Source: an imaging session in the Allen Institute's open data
# A motor cortex neuron that earned water in bouts and then fell quiet

A neuron whose firing buys water for a thirsty mouse is expected to fire more. This one, in the upper motor cortex, fired less as the session went on. It was most active in the first two minutes, fell almost silent while every trial was still being rewarded, and returned in three further bouts, each shorter than the last. Within a bout it kept firing after the water had arrived, although this delayed the next chance to drink. Its activity may express a slow state of the animal, and a few neighbours rose and fell with it. Meanwhile cells in the same patch of cortex followed each trial closely: the approach of the spout, the attempt to lick, and whether water came.

## The circuit and the task

Layer 2/3 of motor cortex combines input from sensory cortex and thalamus with its own recurrent activity, and feeds the deeper neurons that command movement. A brain-computer interface lets the experimenter make one of its cells, the conditioned neuron, the sole cause of reward. In published work on this task, mice raised that neuron's activity about 2.2-fold within 40 trials, mainly late in the trial and just after reward, while most surrounding cells changed little (Daie and colleagues, 2026, preprint).

Here a four-month-old, water-restricted male mouse sat head-fixed in a tube while a two-photon microscope followed 31 hand-picked cells, 150 micrometres deep in primary motor cortex. Their fluorescence is an indirect measure of firing, given below as percentage brightening above rest. The mouse carried the gene-editing enzyme Cas9, but the records name no edited gene, indicator or cell type, and do not say how much training it had had.

After a tone, the conditioned neuron's fluorescence drew a spout towards the mouth. If the spout covered 7 millimetres within ten seconds, a lick released water. After a reward, the next trial could not start until the neuron had quietened. The task lasted 24 minutes, and 53 of 114 trials were rewarded. After twelve straight successes the experimenter raised the signal required 1.9-fold, eased it slightly about ten trials later, and restored it near the eleventh minute.

## The conditioned neuron worked in four bouts

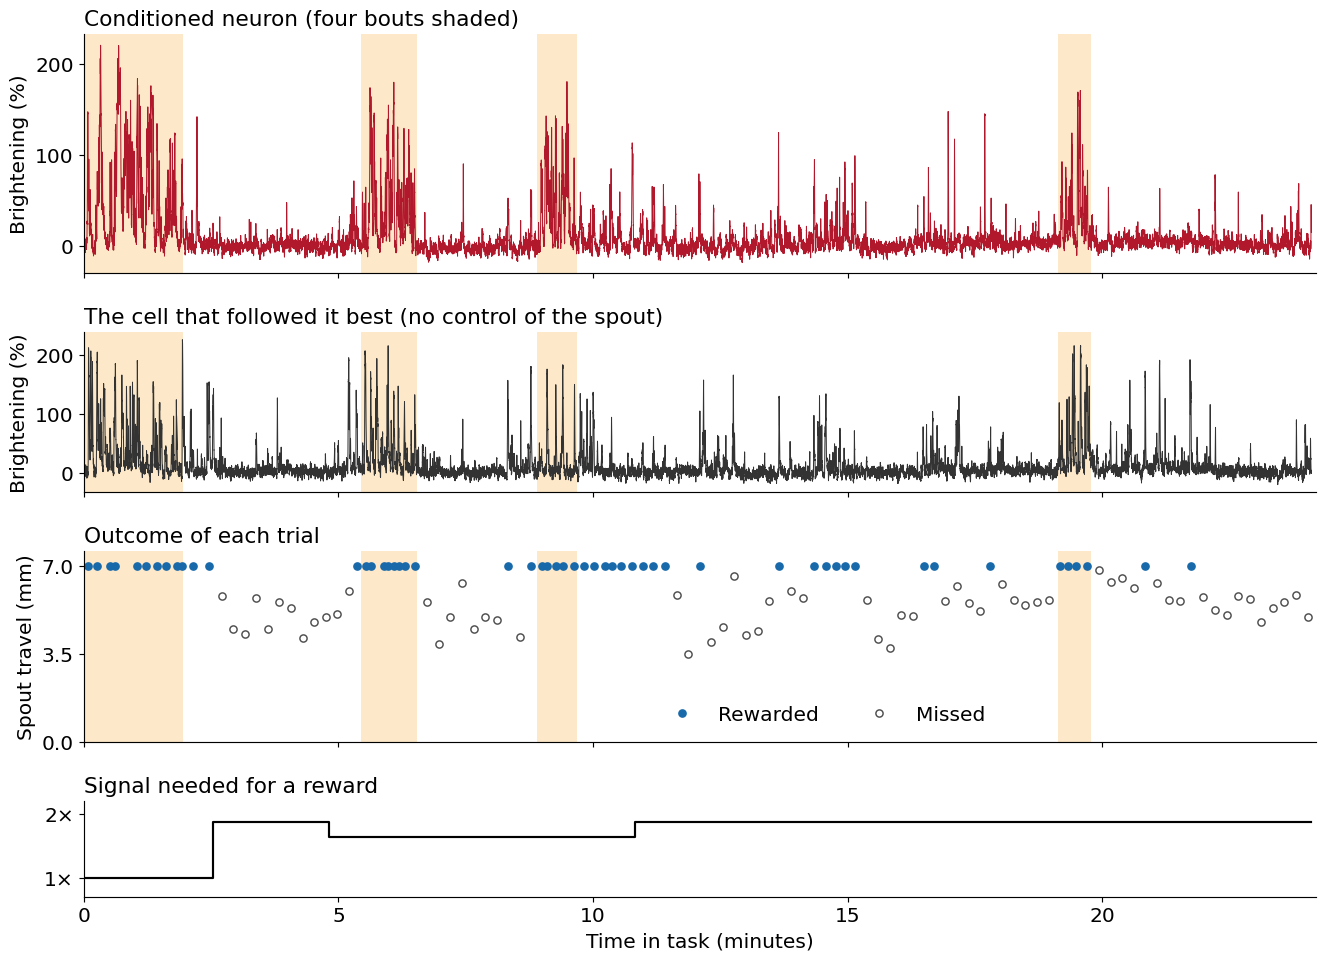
The neuron had four periods of sustained activity, lasting about 117, 65, 47 and 39 seconds. They filled 19% of the session and held 81% of its activity above the noise. Its brightening averaged 45% within bouts and 4% outside them.

Success followed this pattern, as the task dictates. All 26 trials within bouts were rewarded, in a median of 3.7 seconds. Of the other 88 trials only 27 were rewarded, and these took 8.6 seconds. Outcomes therefore ran in streaks: a success was followed by another 77% of the time, a miss by a success only 18% of the time. Success and failure swapped 23 times, against about 42 expected by chance at the same levels of difficulty.

The neuron gained nothing lasting. Its mean brightening over the four quarters of the session was 23%, 14%, 6% and 7%, compared with 10% in a short rest period before the task. Only 7 of the last 30 trials succeeded. The cell was not bleaching or slipping out of view, since its resting brightness varied by less than 4% between quarters and the last bout peaked about as high as the second, near 170%.

Mice in other tasks drift between engaged and disengaged states that last minutes and track pupil size and body movement (Hulsey and colleagues, 2024). A state of that kind, carrying this neuron above and below its firing threshold, is a plausible source of the bouts. Pupil and posture were not available here, so the state could be arousal, a sustained movement, or a deliberate effort that the mouse kept up only briefly.

## Its firing outlasted the trial

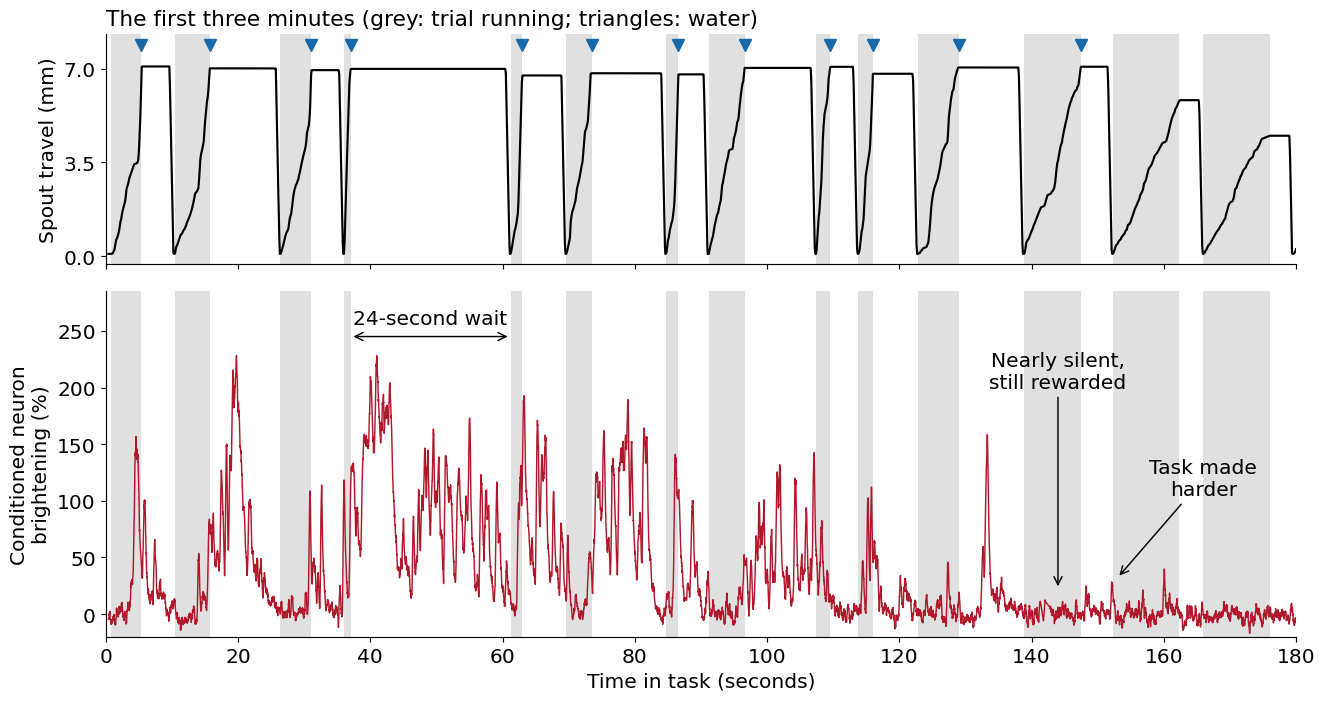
The neuron showed no reliable rise in the second after the tone. That alone says little about control, since in the published work learning also added little early in the trial. What stood out was how long it carried on. On trials within bouts it brightened by 41% while the spout was moving and by 44% in the three seconds after the reward, when firing was useless.

This firing had a shape. It stood at 65% in the second around the reward, as expected of a cell that triggers rewards, dipped to 33% one to two seconds later as the mouse finished drinking, and climbed back to 58% at three to five seconds. Calcium events in this cell decayed in about 0.3 seconds, so the later signal was fresh activity.

That activity had a cost. It stretched the pause between trials beyond five seconds, from the usual four, after 14 of the 26 bout trials, and once to 24 seconds. In all, 72% of the neuron's activity fell between trials, which took up 36% of the time. The rules inflate that share, because firing both ends a trial and prolongs a pause. Crowding the firing into bouts was wasteful too. Replayed through a simulation of the task, the recorded activity earns about 60 rewards, a little above the real 53. The same activity scattered across the session in three-second pieces earns about 80.

Outside bouts the neuron fell back within two seconds of a reward. It was also brighter around licking (15%, against 4% otherwise), partly because its own firing brought the spout within reach. The events of the trial thus left a mark on it, but its main drive seems to have come from an input that outlasted single trials.

## The bouts faded while water was still coming

Each bout built up over a run of successes and peaked on the third to fifth reward. This suggests a loop in which water rouses the animal, the roused cortex drives the neuron, and the neuron brings more water. Reward alone was not enough, however. Only four of twelve runs of success, counting single rewards, contained a bout, and a state rising for its own reasons would give the same order of events.

Nor did reward keep a bout alive. In the first, mean brightening over a trial and the pause after it fell from a peak of 91% on the fourth trial to 2% on the twelfth, with every trial rewarded and before the task was made harder. After the third bout, the neuron dropped from 65% to about 10% and stayed there through ten more consecutive rewards.

A feature of the interface may explain why so little was reinforced. The level at which the spout began to move lay below the cell's resting fluorescence, so the spout crept forward even when the neuron did nothing detectable. On 39 trials without a clear calcium event it still travelled a median of 5 of the 7 millimetres. At the opening difficulty, 59 of the 61 later misses would have been rewarded. Early on, then, firing hastened the water but was hardly needed for it, and later a few small events were enough. One guess is that strong firing brought too little extra benefit to be selected. Another is that the drive behind each bout simply tired. Four bouts cannot separate the two.

## A few neighbours followed the bouts

Over ten-second stretches, three of the other 30 cells rose and fell with the conditioned neuron clearly beyond chance, with correlations of about 0.4 to 0.63, and a few more came close. The typical cell's correlation was below 0.1. Together the neighbours predicted a quarter to a third of the variance in its slow activity, in parts of the session withheld from the prediction.

The sharing was much weaker from moment to moment. Within bouts, at a resolution of a fifth of a second, none of the three correlated with it above 0.13. The cells were active in the same minute but mostly at different instants, unlike a group that fires as one.

The bouts were not a general glow of the tissue: the background common to the quiet cells changed by less than half a percent, and the mean focal depth was unchanged. Licking did not explain them either, since within bouts the neuron averaged 45% whether or not the tongue was touching the spout.

Part of the partnership may be a consequence of the bouts. Rewards came six times a minute within them and 1.3 times a minute outside, and the two best partners followed the task: one fired just before rewards, the other when the spout withdrew. With responses to licking, outcomes and withdrawals taken into account, the best partner kept a correlation of 0.44, while the other two fell to about 0.33, at the edge of chance. A common slow input could account for what remains.

## Other cells followed the attempt and then its result

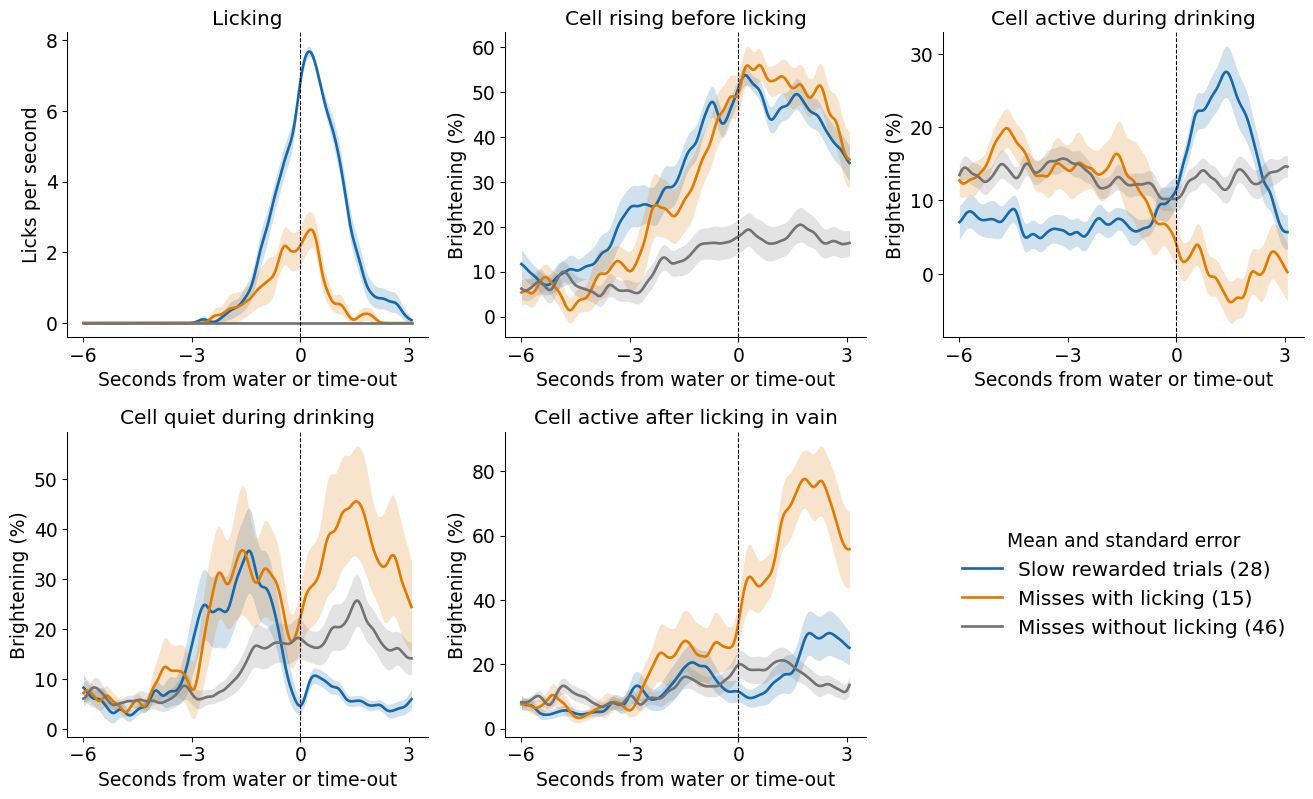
Nine of the 31 cells, including the conditioned neuron, brightened in the last second and a half before a reward, and one dimmed. The creeping spout gave a natural test of what this meant. On 15 misses it came close enough, usually to about a millimetre short, that the mouse licked it and got nothing. Seven cells rose on these trials. On the 46 misses without a lick, rises were weak and unreliable.

One of the clearest cells began climbing before the tongue first touched. It gained about 35% both on slow successes, those taking over six seconds, and on misses with licking. On misses where the spout came nearly as close but no lick followed, most of them late in the session, it gained only 13%. Its activity thus seems to go with the animal's attempt more than with elapsed time or the nearness of the spout.

Until the last moment, the neighbours could not reliably tell a slow success from a miss with licking. Their joint activity in the final second ranked the two kinds of trial correctly in 52% of withheld pairs, which is chance. About a second after the outcome, the figure was 90%. Eight cells then differed, three of them strongly, and seven of the eight were more active after the failure. One reached 65% after licking in vain, against 20% after water. Another was active as the spout approached, fell quiet as vigorous licking began, and stayed at 6% during drinking, but rebounded to 39% when no water came. The single cell that preferred success stood at 22% during drinking and near zero after a failed attempt.

Outcome-dependent neurons are known in rat motor cortex during grasping (Viaro and colleagues, 2025). The cells here need not carry abstract error signals, and nothing shows that they could teach the conditioned neuron. The mouse licked about 15 times on a success and four or five times on a failed attempt, so that licking alone told the outcomes apart in 98% of pairs, and it presumably moved differently in other ways. The three cells still differed when compared from the last lick, so the earlier end of licking is not the whole explanation. Plausibly, drinking suppresses a set of cells involved in reaching for the spout, and without water they carry on.

## A fast response to the spout wore away

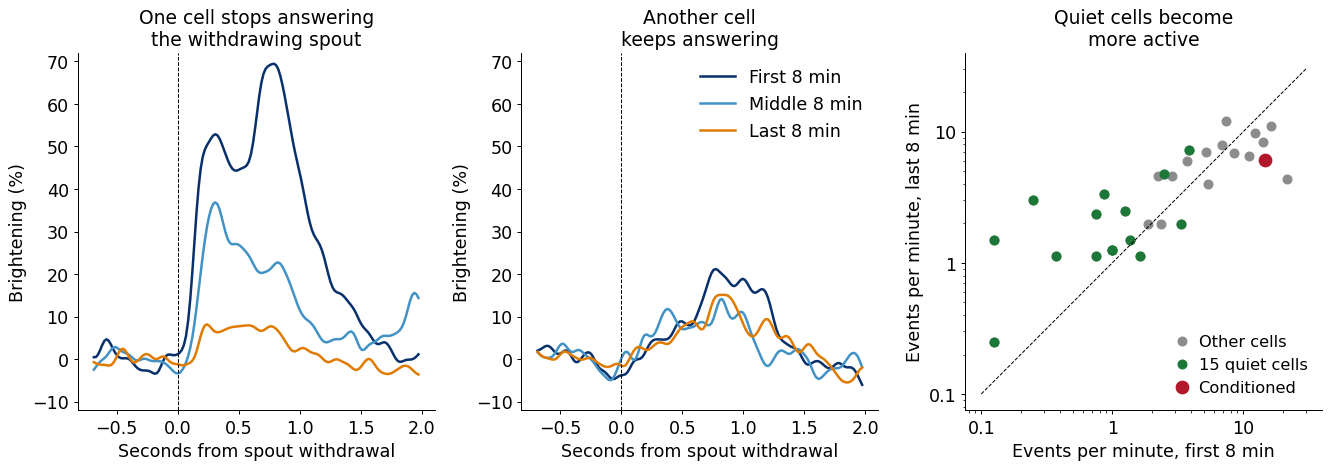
Before each trial the spout slid back to its starting point. One cell began to respond about 0.1 seconds into this movement, well ahead of the tone, which came 0.45 to 0.8 seconds in. The speed suggests a sensory input, perhaps from the whiskers or the sound of the motor, or a quick reflex movement.

This response nearly vanished during the session. After missed trials, where drinking cannot confuse the comparison, it averaged 52% in the first eight minutes, 23% in the next eight and 6% in the last. Across all trials, responses larger than 30% followed 28 of 39 withdrawals at first and 2 of 36 at the end. The cell was still visible and excitable, with unchanged resting brightness and a late event exceeding 200%. Two other cells with smaller responses to the withdrawal and tone kept them (10% early and 8% late in one, 9% and 13% in the other). Information about the new trial was therefore still reaching the cortex.

Habituation of one input could do this. So could a loss of shared background drive, since the cell was one of the conditioned neuron's slow partners and its overall event rate fell fivefold. But the last bout did not bring the response back: it averaged about 90% during each of the first three bouts and only 19% over the four withdrawals of the fourth. That hints at a gradual change separate from the bouts, such as habituation or waning thirst.

Behaviour changed too, though later. When a missed spout came within about 1.5 millimetres of its goal, the mouse licked on 10 of 12 occasions in the first sixteen minutes and on 5 of 18 afterwards. It had not given up on water, since it collected every reward within 0.2 seconds, but it less often touched a spout that stopped short.

## Activity was sparse, and most cells did not fade

Counting only clear calcium events, those of at least 50%, the median cell produced 3.2 per minute, with a range from 0.1 to 14. A typical event reached 66% and decayed with a time constant of about 0.3 seconds. These probably reflect bursts, with single spikes going unseen. Six cells supplied 47% of all events, while twelve had fewer than two per minute. Because the cells were picked by eye, the full population is probably quieter still.

The late decline was not a general silencing. Between the first and last eight minutes, the eight busiest cells, ranked by their activity in the middle of the session, dropped from 767 events to 500. Nearly all of that loss belonged to the conditioned neuron and its two best partners; the other five, taken together, held steady. The fifteen quietest rose from 154 events to 275, and most of them increased.

One guess is that the engaged state drives a few cells hard and, through local inhibition, holds down the rest, which are released as it wanes. Two observations count against this. The quiet cells stayed active during the conditioned neuron's last bout, and their increase came at about the time the image shifted by a few micrometres, which could have changed how well they were seen. Their rise is the least secure of the findings.

## What the session does and does not show

Many cells also appeared to share a rhythm with a period of seven to ten seconds, which could be mistaken for a vascular or neural oscillation. It consisted of abrupt steps locked to the microscope's own position checks, and was almost certainly the automatic focus overshooting. It changed the typical cell's brightness by about 4% and the conditioned neuron's by 2% at most, enough perhaps to tip a marginal trial but far too little to make a bout. The brightening values above allow for it.

This is one neuron in one mouse on one day, under a forgiving and then a stricter reward rule. It says nothing about an effect of Cas9, and it does not contradict the learning seen on average in this task. It does show that a motor cortex neuron can deliver long runs of success without any lasting increase in its activity, and that reward can fail to sustain the firing that earns it, even while nearby cells follow each attempt and its result.

